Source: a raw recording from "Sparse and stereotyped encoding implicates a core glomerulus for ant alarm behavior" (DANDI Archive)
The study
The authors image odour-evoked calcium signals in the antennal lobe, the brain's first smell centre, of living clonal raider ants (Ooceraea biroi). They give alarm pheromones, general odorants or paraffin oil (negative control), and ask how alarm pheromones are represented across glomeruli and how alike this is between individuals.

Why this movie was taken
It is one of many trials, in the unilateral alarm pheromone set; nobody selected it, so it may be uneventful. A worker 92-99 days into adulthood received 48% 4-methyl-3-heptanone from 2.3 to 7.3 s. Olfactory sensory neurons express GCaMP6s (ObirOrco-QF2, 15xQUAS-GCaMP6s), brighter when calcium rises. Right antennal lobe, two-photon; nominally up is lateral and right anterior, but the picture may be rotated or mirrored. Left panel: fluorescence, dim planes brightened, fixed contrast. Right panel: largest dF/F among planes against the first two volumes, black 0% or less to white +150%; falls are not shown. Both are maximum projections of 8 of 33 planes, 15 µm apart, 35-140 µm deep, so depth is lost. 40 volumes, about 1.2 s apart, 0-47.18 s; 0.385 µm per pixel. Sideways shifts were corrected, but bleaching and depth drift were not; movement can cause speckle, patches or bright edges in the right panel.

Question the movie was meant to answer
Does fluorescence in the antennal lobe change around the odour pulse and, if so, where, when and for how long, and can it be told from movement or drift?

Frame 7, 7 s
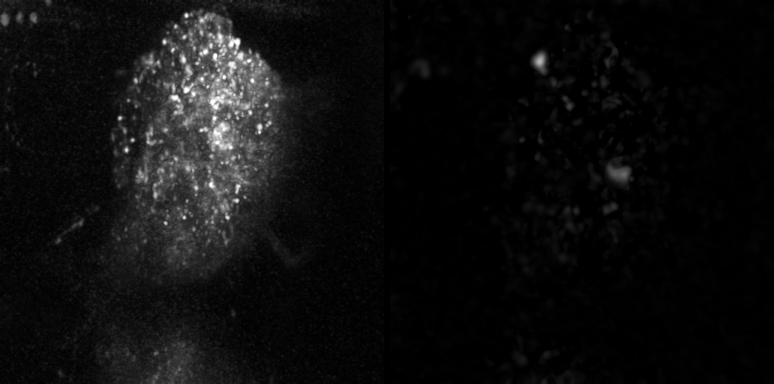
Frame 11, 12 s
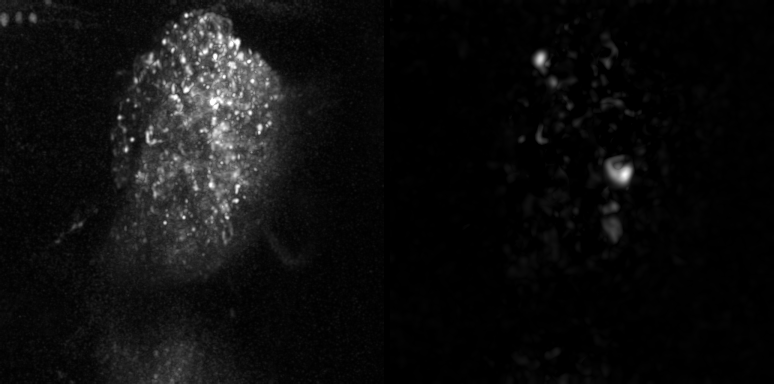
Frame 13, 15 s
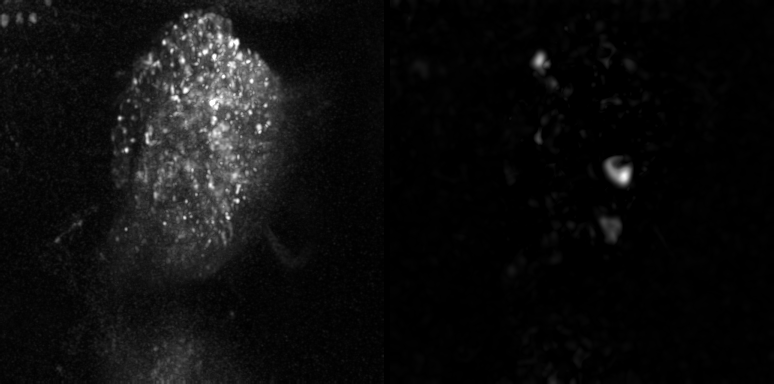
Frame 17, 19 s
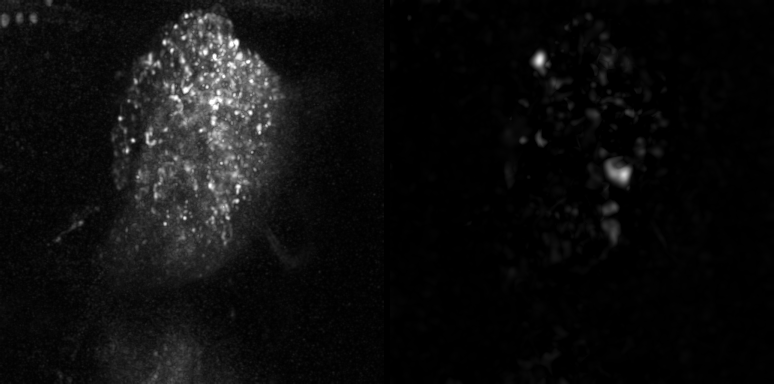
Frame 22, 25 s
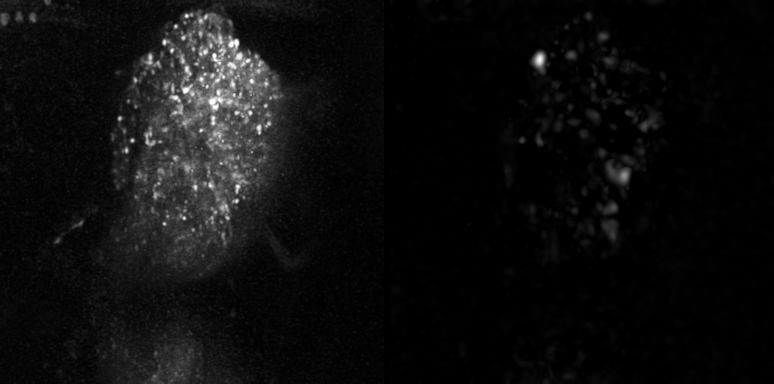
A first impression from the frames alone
Two glomerulus-like patches answer one pulse with opposite kinetics: one persists about 40 s, the other starts later and decays. Seen: the marginal patch is clear at 5 s, and stays compact, fixed and bright to 47 s. The inner patch is faint at 6 s, becomes the strongest by about 10-12 s, falls to about half by 25 s and is lost by 38 s. Established: GCaMP6s unbinding takes seconds at most, so it does not explain a 40 s plateau. Inference: the two receptor channels may differ in sensitivity to lingering ketone, adaptation or terminal calcium clearance, so one pheromone could be carried by a brief and a lasting channel. A prolonged channel could suit a sustained alarm state. The summary says a repeat in this ant behaved alike, which weakens drift as the explanation. A lasting depth offset could still inflate the marginal plateau.

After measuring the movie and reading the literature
One alarm-scent spot stays lit, another fades
After a 5-second puff of alarm scent, one small spot in an ant's smell centre stayed bright for about 40 seconds while another faded; the pair was clear in 2 of 4 recordings with this scent (two ants) and weaker in a third.

Ants sense airborne alarm signals through axons that end in glomeruli. If different terminals switch off at different times, one puff leaves both a short and a lasting trace.

Limits first. No paraffin oil movie was offered, and no single planes, depth registration, vapour measurement or spikes. The claimed later start of the inner patch fails in one of three movies: both patches rise at 4.8 s in the other ant.

In the main movie the marginal patch rises from 4.8 s, is near 75% at 7 s and still 73% at 46 s. The inner patch peaks at 120% at 12 s, is at 60% at 25 s and 1% at 46 s. A blind search using only the rise at 8-16 s ranks them first and second. Around the marginal patch the tissue keeps its appearance (correlation 0.94 or more). Around the inner patch it dims by 22% and changes (0.68), so its fall is probably steepened; locally corrected it still ends at about a fifth of peak.

Counting this movie, the pair is clear in 2 of 4 ketone movies, from two ants. It is weaker in the repeat from this ant, where the marginal spot is strong and has the same branched shape but the inner rises only +45%. It is not established in the third ant. Under a related pheromone the marginal spot does not plateau, while another site does persist.

Could processing create it? The panels are maximum projections of planes 15 µm apart. A terminal drifting out of a plane would look like decay, one drifting in like persistence, and the right panel hides falls. Weak changes of +30-50% are in fact matched or outnumbered by falls and show every time course. The main marginal plateau is hard to obtain that way, given its graded rise, stable surround and repeat; the inner decay could be partly so. A third patch has intermediate decay, so two discrete classes are not shown.

The cause is untested. Lingering ketone on a sensitive receptor and slow terminal calcium both fit. In flies a 5 s odour already gives 40-90 s of terminal calcium, partly from stores, and glomeruli differ in persistence. What remains as new is this contrast for an alarm ketone within an ant lobe. The source paper could not be opened; its follow-up's captions describe plotted time series for alarm-sensitive glomeruli, so it may already be visible in print.

Verdict: the difference in persistence is probably real, in two ants; timing of onset, mechanism and any link to sustained alarm are not shown.

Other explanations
1. Depth drift brings a bright fibre into view at the margin. For: planes 15 µm apart, no depth registration; surround correlation 0.70 in the second ant. Against: 0.94-0.98 in the main movie, graded onset, same shape in the repeat, absent under heptenone despite more tissue falls there (35). About 7%.
2. Drift or bleaching removes the inner signal and both really persist. For: inner surround dims 22%, correlation 0.68; in the repeat the raw inner signal ends below baseline. Against: after local correction the inner patch still ends at 0.21-0.35 of peak in all four ketone movies (0.23-0.42 by the blind method). About 13% as whole cause; about 40% as contributor.
3. Lingering ketone holds a more sensitive receptor on. For: 48% source; earlier marginal onset in 2 of 3. Against: same onset in the other ant; vapour not measured. About 45% as mechanism.
4. Slow terminal calcium from internal stores. For: reported in flies after 5 s pulses. Against: not tested here. About 35%.
5. Indicator kinetics or display clipping. Slow unbinding alone is too short (established knowledge). Right-panel clipping is serious only in the second ant (96% of marginal pixels); its left panel, at most 9% clipped, still shows persistence. About 5%.
6. Parts of one glomerulus. The two lie about 55 µm apart in the projection; unlikely.

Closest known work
Nearest: PMC3226658 (opened). Drosophila olfactory neuron terminals: a 5 s odour gives calcium responses of about 40-90 s depending on odour, with a delayed part from internal stores. Same: pulse length, compartment, long outlasting. Differs: fly, aequorin, general odours, no comparison of two glomeruli.
PMC5960692 (opened): fly ORN axons classed per glomerulus as on, off or prolonged after 10 s pulses. Same: offset kinetics differ among glomeruli. Differs: fly, no alarm pheromone.
PMC11265976 (opened): same ant line and ketone, glomerular time series; no statement found that one persists and another decays to this ketone.
PMC4994068 (opened): strong odour gives sustained fly OSN firing for seconds; cause left open between lingering odour and cascade.
PMC6581506 (opened): fly terminal calcium stays up during long stimulation; not about after a pulse.
PMC2841603 (opened): ant projection neurons with varied offsets, some prolonged; second-order cells, 1 s pulses.
PMC3499765 (opened): fly OSN dynamics depend on receptor type.
Left as new: the contrast within one ant lobe, for an alarm ketone, at two positions.

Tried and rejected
Against the reading: (a) weak sites (+30-50%) are about as many as equal falls (main 6/6, other ant 19/16, third ant 9/8) or fewer (repeat 6/22), and their late/early ratios run from -0.86 to 3.45, so only strong responders count. (b) Persistence is not confined to the marginal spot: a different site persists under heptenone (late/early 1.4-1.6), and the decaying spot in the second ant is still at +40-47% late. (c) The inner patch of the repeat is weak. (d) The heptenone transient at the margin depends on placement: +23% at 7 s in one disc, -4% mean over 8-16 s in another. (e) A third main-movie patch at about (230, 224) has an intermediate decay (late 0.11 raw, 0.33 corrected), so two discrete classes are not shown.
Rejected as causes in the main movie: left-panel saturation and repeated frames (frame differences 3.0-4.2). Not pursued: a diffuse glow outside the lobe at 5-6 s. Trial order is unknown, so carry-over is untested, though the marginal patch starts dim in both trials. Literature searches found no identical report.

